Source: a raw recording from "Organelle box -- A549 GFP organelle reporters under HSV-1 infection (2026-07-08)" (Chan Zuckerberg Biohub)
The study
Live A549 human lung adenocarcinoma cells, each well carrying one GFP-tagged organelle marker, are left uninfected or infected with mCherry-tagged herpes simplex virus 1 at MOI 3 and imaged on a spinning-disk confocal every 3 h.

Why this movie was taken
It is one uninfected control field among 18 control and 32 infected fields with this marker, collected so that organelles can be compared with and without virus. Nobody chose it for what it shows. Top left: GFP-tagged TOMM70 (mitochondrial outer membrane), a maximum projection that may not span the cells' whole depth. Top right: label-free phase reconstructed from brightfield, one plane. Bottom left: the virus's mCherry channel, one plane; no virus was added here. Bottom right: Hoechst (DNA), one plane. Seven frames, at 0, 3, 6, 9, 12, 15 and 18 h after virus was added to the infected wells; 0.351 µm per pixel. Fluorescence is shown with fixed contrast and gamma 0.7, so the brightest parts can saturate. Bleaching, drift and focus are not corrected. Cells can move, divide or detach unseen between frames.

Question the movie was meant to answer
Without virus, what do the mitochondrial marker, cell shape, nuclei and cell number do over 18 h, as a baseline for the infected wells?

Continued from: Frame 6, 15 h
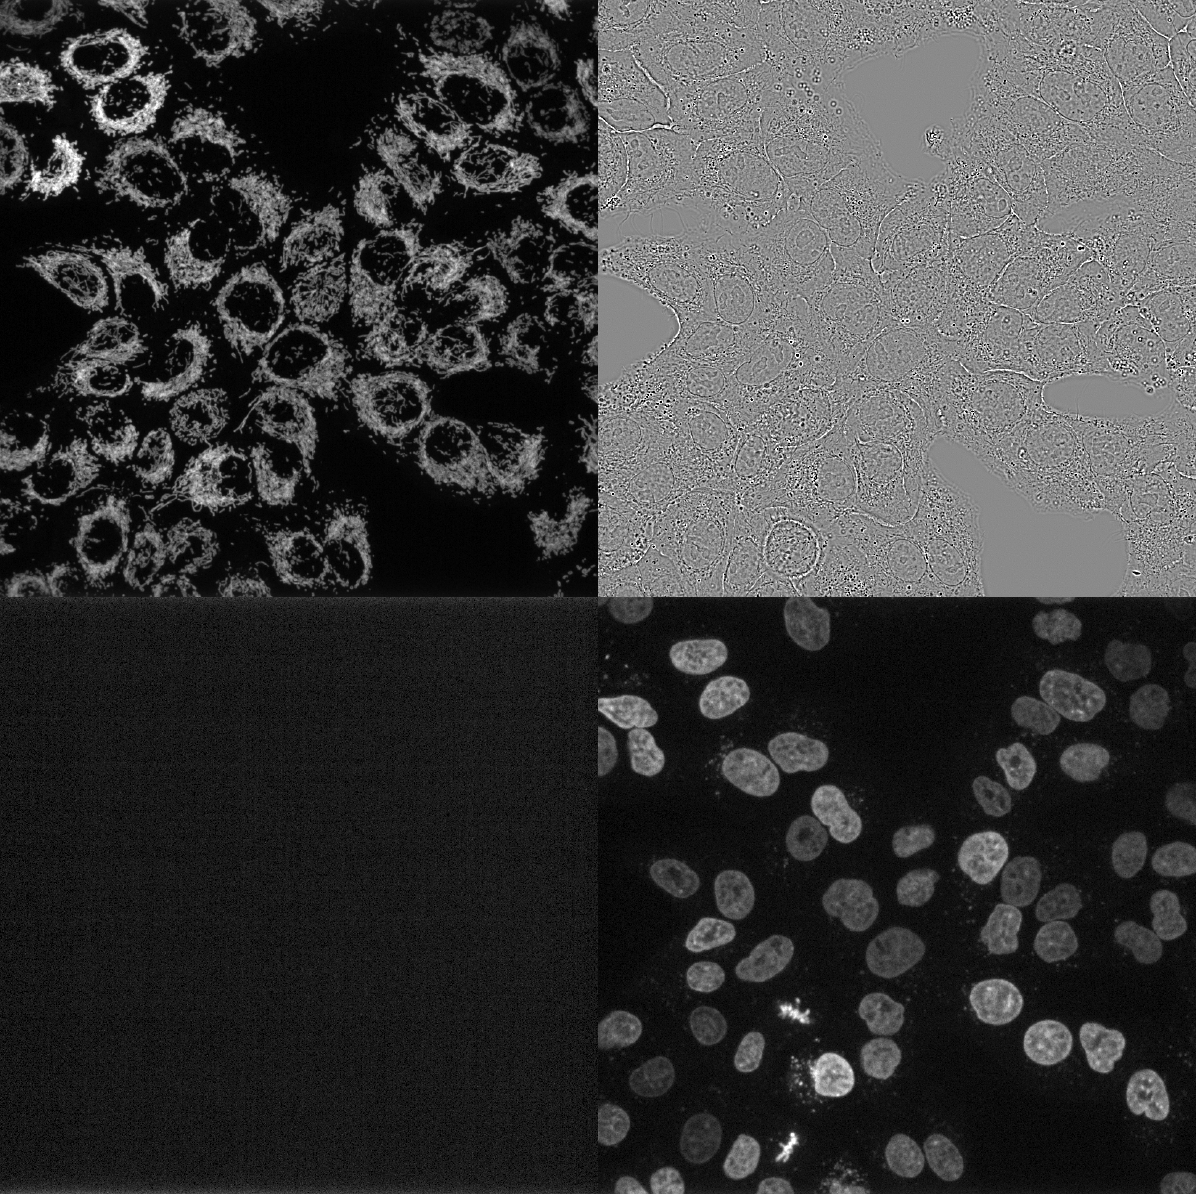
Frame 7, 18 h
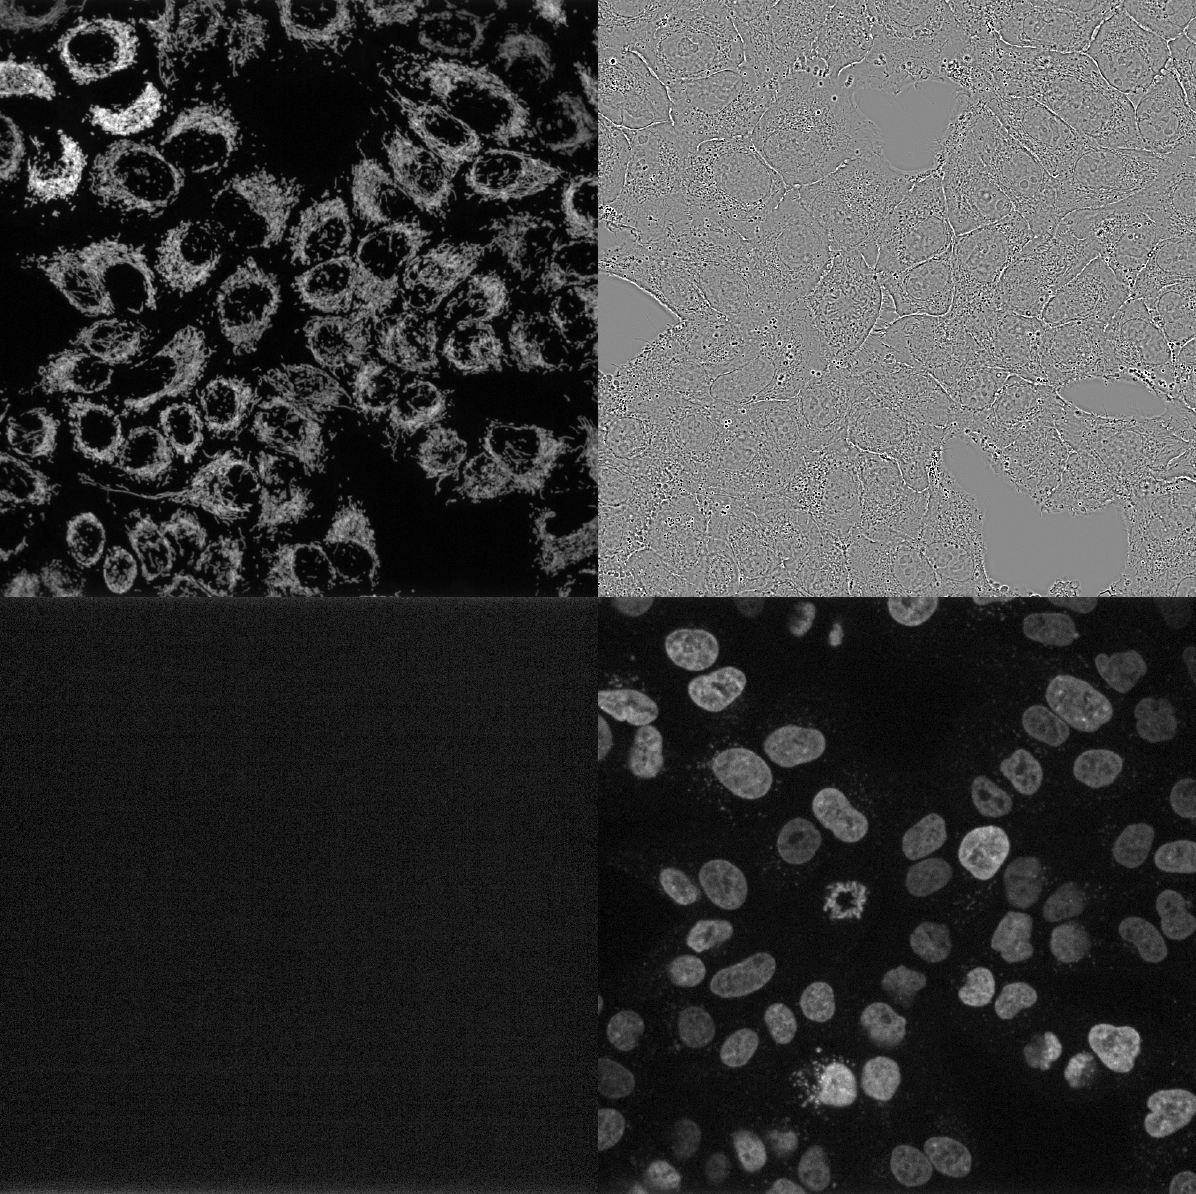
The uninfected cells end the series with their busiest interval: about seven divisions were completed since 15 h. Both metaphase-like cells have almost certainly divided: each chromatin bar has gone, with small interphase nuclei and compact tubular TOMM70 networks nearby. Five other parents probably divided too: one dim cell at lower left, one in the centre, two along the lower-right gap and one at the upper edge. There, a single large nucleus has become two small compact ones with a new cell border between them and ordinary tubular mitochondria on each side, so they are fresh daughters rather than dying cells. A mottled, partly blurred pair by the lower-right gap may still be re-forming nuclei or lie out of focus.

In the central island, a lobed nucleus has become a chromatin ring, probably prometaphase or a metaphase plate viewed end-on. Its mitochondria remain short rods around the chromosomes, again without complete fragmentation.

One upper-left cell has gathered its mitochondria into a dense crescent beside its nucleus. Its total TOMM70 did not rise, so compaction explains the brighter look. The cell with puncta has stretched its threads into one long process.

Over 18 h, nuclei rose from about 55 to 72 and open ground shrank from about 28% to 6% of the field. Mitochondria stayed tubular and perinuclear despite reversible remodelling, no clear death appeared, and mCherry stayed at background.

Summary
Uninfected A549 cells spread, crawled and divided for 18 h, while TOMM70-labelled mitochondria stayed mainly short tubules around the nucleus. At 0 h, islands of interphase cells had open ground around them. By 3 h some narrow cells had flattened, probably through adhesion and actin-driven spreading. Paired small nuclei pointed to about two completed divisions by 6 h, three more by 9 h, three by 12 h, two or three by 15 h and seven by 18 h. One nucleus was condensing at 9 h and had divided by 12 h; one probable prometaphase appeared at 12 h, two chromatin bars at 15 h, one in a sharply rounded cell, and a chromatin ring at 18 h.

Daughters received tubular networks that settled around their nuclei as they re-spread. Mitochondria were also redistributed in interphase: one cell extended long threads at 3 h, stretched them to both sides by 9 h, regathered them at 12 h and extended them again by 15 h, probably along microtubules. Proliferation and spreading together shrank the gaps from about 28% to 6% of the field.

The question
This field answers the question clearly for general behaviour and partly for rates. Mitochondria remained tubular and mostly perinuclear in every frame, with reversible threads and crescents. Field-wide TOMM70 signal stayed within about 5%, so with more cells the signal per cell fell. Cells flattened and filled gaps, rounding briefly in mitosis (15 h). Nuclei stayed smooth to lobed, condensing only around apparent mitoses (9 to 18 h), and rose from about 55 to 72, close to the gain expected from the divisions followed. Two other control fields also gained nuclei, by roughly 60% and 30%, so rates vary. Typical nuclear Hoechst brightness more than halved, through dye dilution, spreading or bleaching, so infected nuclei need time-matched controls. I saw no clear death. The mCherry channel stayed at background. Three-hour gaps hide mitotic duration, and TOMM70 does not report mitochondrial function.

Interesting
1. Mitochondria stayed as short rods or tubules in the 15 and 18 h mitotic cells. Drp1-driven mitotic fission may be incomplete in this line, or the tag may alter it; one study covered in a review also found similar shapes in interphase and mitosis [PMC8595210]. Moderately sure, because projection can merge fragments. Test: image z-stacks every minute or two, with a matrix marker in untagged cells and Drp1 depletion.

2. Some cells held their mitochondria in one-sided crescents, at every time point. One upper-left crescent closed into a ring at 9 h as its nucleus condensed; both daughters kept rings at 12 and 15 h, and one formed a crescent by 18 h. One-sided clustering therefore needs no virus, may follow the cell cycle, and may reflect centrosome position or polarity. HSV-1 gathers mitochondria near the nucleus in keratinocytes [PMC6132932], so scoring must allow for this. Sure of the pattern, unsure of the cause. Test: label centrosomes and microtubules with a cell-cycle reporter, then depolymerise microtubules or inhibit dynein.

3. One strongly Hoechst-stained cell (about 2.5 to 4 times the typical nuclear total) kept bright puncta beside its nucleus for 18 h without visibly dividing, while remodelling its mitochondria. Fainter puncta lie beside many other nuclei here and in other control fields, so they are common rather than a sign of one damaged cell. They showed no clear match to TOMM70; dye in lysosomes, cytosolic DNA or mycoplasma remain possible. Sure they persist, unsure what they are. Test: LysoTracker, anti-DNA staining, mycoplasma PCR and a cell-cycle reporter.

